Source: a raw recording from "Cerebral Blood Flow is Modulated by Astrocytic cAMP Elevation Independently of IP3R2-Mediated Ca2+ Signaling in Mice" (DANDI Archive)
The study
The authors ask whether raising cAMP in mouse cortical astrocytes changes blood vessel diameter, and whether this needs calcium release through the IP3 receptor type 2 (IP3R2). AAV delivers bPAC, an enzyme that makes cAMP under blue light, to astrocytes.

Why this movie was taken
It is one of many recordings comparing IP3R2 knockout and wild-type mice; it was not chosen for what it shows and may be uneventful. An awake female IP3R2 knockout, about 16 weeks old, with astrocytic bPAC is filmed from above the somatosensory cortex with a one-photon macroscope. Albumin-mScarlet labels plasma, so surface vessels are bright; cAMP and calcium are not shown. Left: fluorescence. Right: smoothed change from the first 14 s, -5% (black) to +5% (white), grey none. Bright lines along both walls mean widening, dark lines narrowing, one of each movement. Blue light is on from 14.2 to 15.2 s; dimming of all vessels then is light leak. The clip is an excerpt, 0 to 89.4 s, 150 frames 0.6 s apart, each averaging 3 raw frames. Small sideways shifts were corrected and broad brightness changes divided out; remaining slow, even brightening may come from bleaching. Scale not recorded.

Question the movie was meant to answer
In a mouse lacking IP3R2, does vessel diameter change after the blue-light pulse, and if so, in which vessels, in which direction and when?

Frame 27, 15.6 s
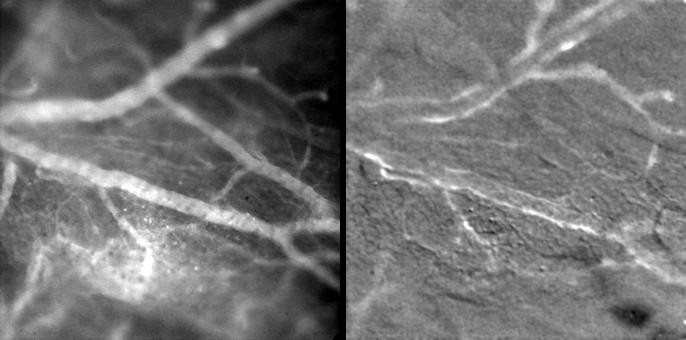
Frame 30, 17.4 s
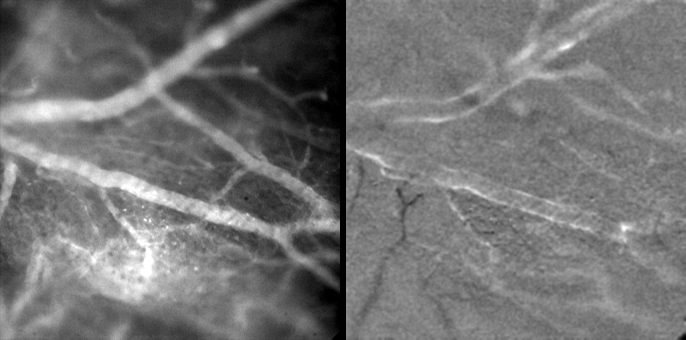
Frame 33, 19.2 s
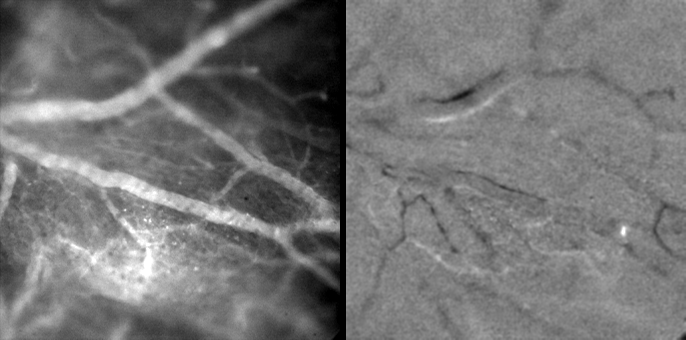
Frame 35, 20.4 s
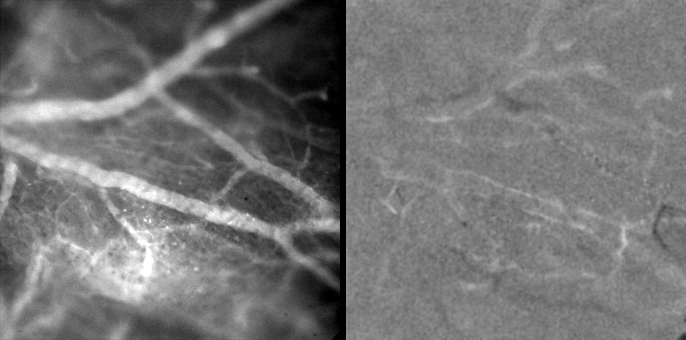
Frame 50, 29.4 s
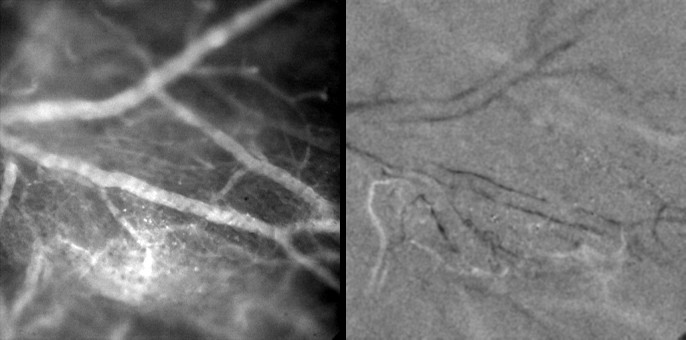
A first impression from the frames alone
The post-light dilation shares its spatial pattern with later unlit, movement-linked dilations. The frames show the same set of vessels widening at 15.6-16.2, 52.8-53.4, 61.2-64.2 and 87.0-88.2 s, with the diagonal vessel left out each time. The same embossed tissue and dark patch beyond the forks accompany them. Only the first followed light, and the last was at least as large (13-17% against 12-16%). Inference: the pulse probably engaged an existing whole-bed reaction such as startle, arousal or a pressure rise, rather than a separate astrocyte-cAMP route. A cAMP part could still be hidden within it. The repeats offer a within-movie template that could be subtracted.

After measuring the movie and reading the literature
Light-evoked artery widening matches spontaneous movement-linked widening
In one awake mouse the surface vessels that widened just after a blue-light pulse widened again in nearly the same pattern, size and speed when the brain moved with no light on, and three other mice that did not move at the light showed no quick widening, so the first response looks like startle or arousal, although its cause was not tested.

The decisive tests, light without bPAC, masked light and a behaviour record, could not be run, so the cause stays inferred.

Within 2 s of the blue pulse the surface arteries of this awake knockout widened by about 7-15% and were back in about 3 s; a diagonal vessel, probably a vein, did not change. All three large unlit episodes, at 53, 61-64 and 87 s, repeat that pattern. Change maps correlate 0.84-0.92 with the post-light map against 0.33 at most in quiet windows. The last is equal in size (9.7 against 9.5%) and timing. Embossed tissue and the dark patch recur, so the brain shifted similarly. But a 4% widening at 46.8 s came without visible shift: movement is a companion, not a requirement.

Unlit episodes predict 96% of the post-light vessel pattern and the remainder is like that between unlit episodes. This test is weak by itself, since it mostly says arteries respond and veins do not; among responding vessels the match is moderate (r 0.69-0.80).

The other recordings are more telling. The same mouse repeated the response, 17 of 19 segments, and repeated it unlit. Another knockout moved at the light and widened weakly, 3 of 12. Three mice, one knockout and two wild types, did not move, and 0 of 33 traced segments widened by 3%, though some of those segments widened later without light. Thus the fast response goes with light-locked movement in all six recordings, but only two mice carry the positive side, and bPAC expression and light delivery are unknown.

I judge arousal or startle the likely cause of the fast response (about 75%). Fast cAMP, direct photodilation, pressure alone and artefact are less likely. This says nothing against a slow cAMP effect. The non-moving knockout widened gradually, about +1% at 30 s, +3% at 60 s and +8% by 84-87 s, and both wild types rose 1-2%. In the main movie there was no sustained widening at 20-45 s.

Shared baselines and smoothing could inflate map similarity, but widths were measured on the fluorescence panel. Averaging to 0.6 s hides whether movement led. The excerpt ends at 89 s.

The nearest opened paper, PMC10487464, found 17.9% dilation to a blue LED in awake control mice lacking the opsin and attributed it to visual startle; fidget-driven arterial dilation is established (PMC8802326). The source paper was not reachable; its record lists startle and control comparisons. What remains new is the match within one recording and the missing fast response in non-moving mice: useful for reading the data, a new case of a known effect.

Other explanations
1) Fast astrocyte-cAMP dilation (about 10%). For: follows the pulse in a bPAC mouse; an arterial pattern is expected. Against: equal unlit episode, simultaneous movement, 0 of 33 segments in three non-moving bPAC mice (unless bPAC or light failed there; expression unknown), no sustained tail in the main movie (+0.09 +/- 0.2% at 20-45 s). A small part within about 1.5% rms per vessel, or cAMP that causes arousal, is not excluded.
2) Direct photodilation of arteriolar muscle (about 5%). For: shown in naive anaesthetised mice (PMC5290324). Against: does not explain movement or unlit episodes; 0 of 33 in three illuminated mice; power here unknown.
3) Passive pressure rise in the arousal reaction as sole cause (about 6%). For: peak within 2 s of light on. Against: vein does not widen at once, though in rec_16130423 a presumed vein widens 4.6% 2-4 s later, which could be pressure or drainage; PMC8802326 says movement-driven dilation is locally blockable.
4) Focus or motion artefact (about 4%). For: embossing and dark patch at the same frames. Against: stable vein widths at those frames; frames 28-29 stay wide as embossing falls; 46.8 s widens without embossing.

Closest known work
PMC10487464 (opened), nearest: awake mice, thinned skull, albumin-mScarlet, blue LED. Arterioles widened 14.5% with the astrocyte opsin and 17.9% in control mice without it, read as visual sensing of the LED causing startle-related activity; direct light not excluded. Same: transient, light-locked, similar size, same explanation. Differs: Gq opsin not bPAC, 3 s light; no matching to unlit episodes in the same recording in the passages read. Left as new: that within-recording match, and absence of the fast response in three bPAC mice that did not move.
PMC8802326 (opened passages): fidgets and brief whisks dilate pial arteries. No optogenetics.
PMC5290324 (opened passages): blue light dilates arterioles in naive anaesthetised mice.
PMC7556878 (abstract; opened, only a reference list matched): locomotion dilates cortical arteries.
PMC6981284 (opened passages): air-puff startle raises astrocyte calcium with little cAMP; no vessels.

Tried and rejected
Lag of movement versus dilation: broad peak at -1 to +1 frame (r 0.55-0.65), order unresolved. Unaligned scaling of the 87 s episode left apparent light-specific excess in side branch +2.9, descending branch +3.5 and low fork +2.3%; after peak alignment these are +1.7, +1.2 and -0.6, but the upper trunk keeps +1.3 to +2.1, so vessel-level residuals are not settled. Template projection in rec_16130418, 411 and 400 is dominated by drift and vasomotion (pre-light r up to 0.61 in 411) and was replaced by width tracing, whose positive controls are 15 of 20 and 17 of 19. That tracing covers few segments in rec_16130411 (8) and misses several large vessels there, and does not separate arteries from veins. Upper diagonal and bottom-left segments too noisy.

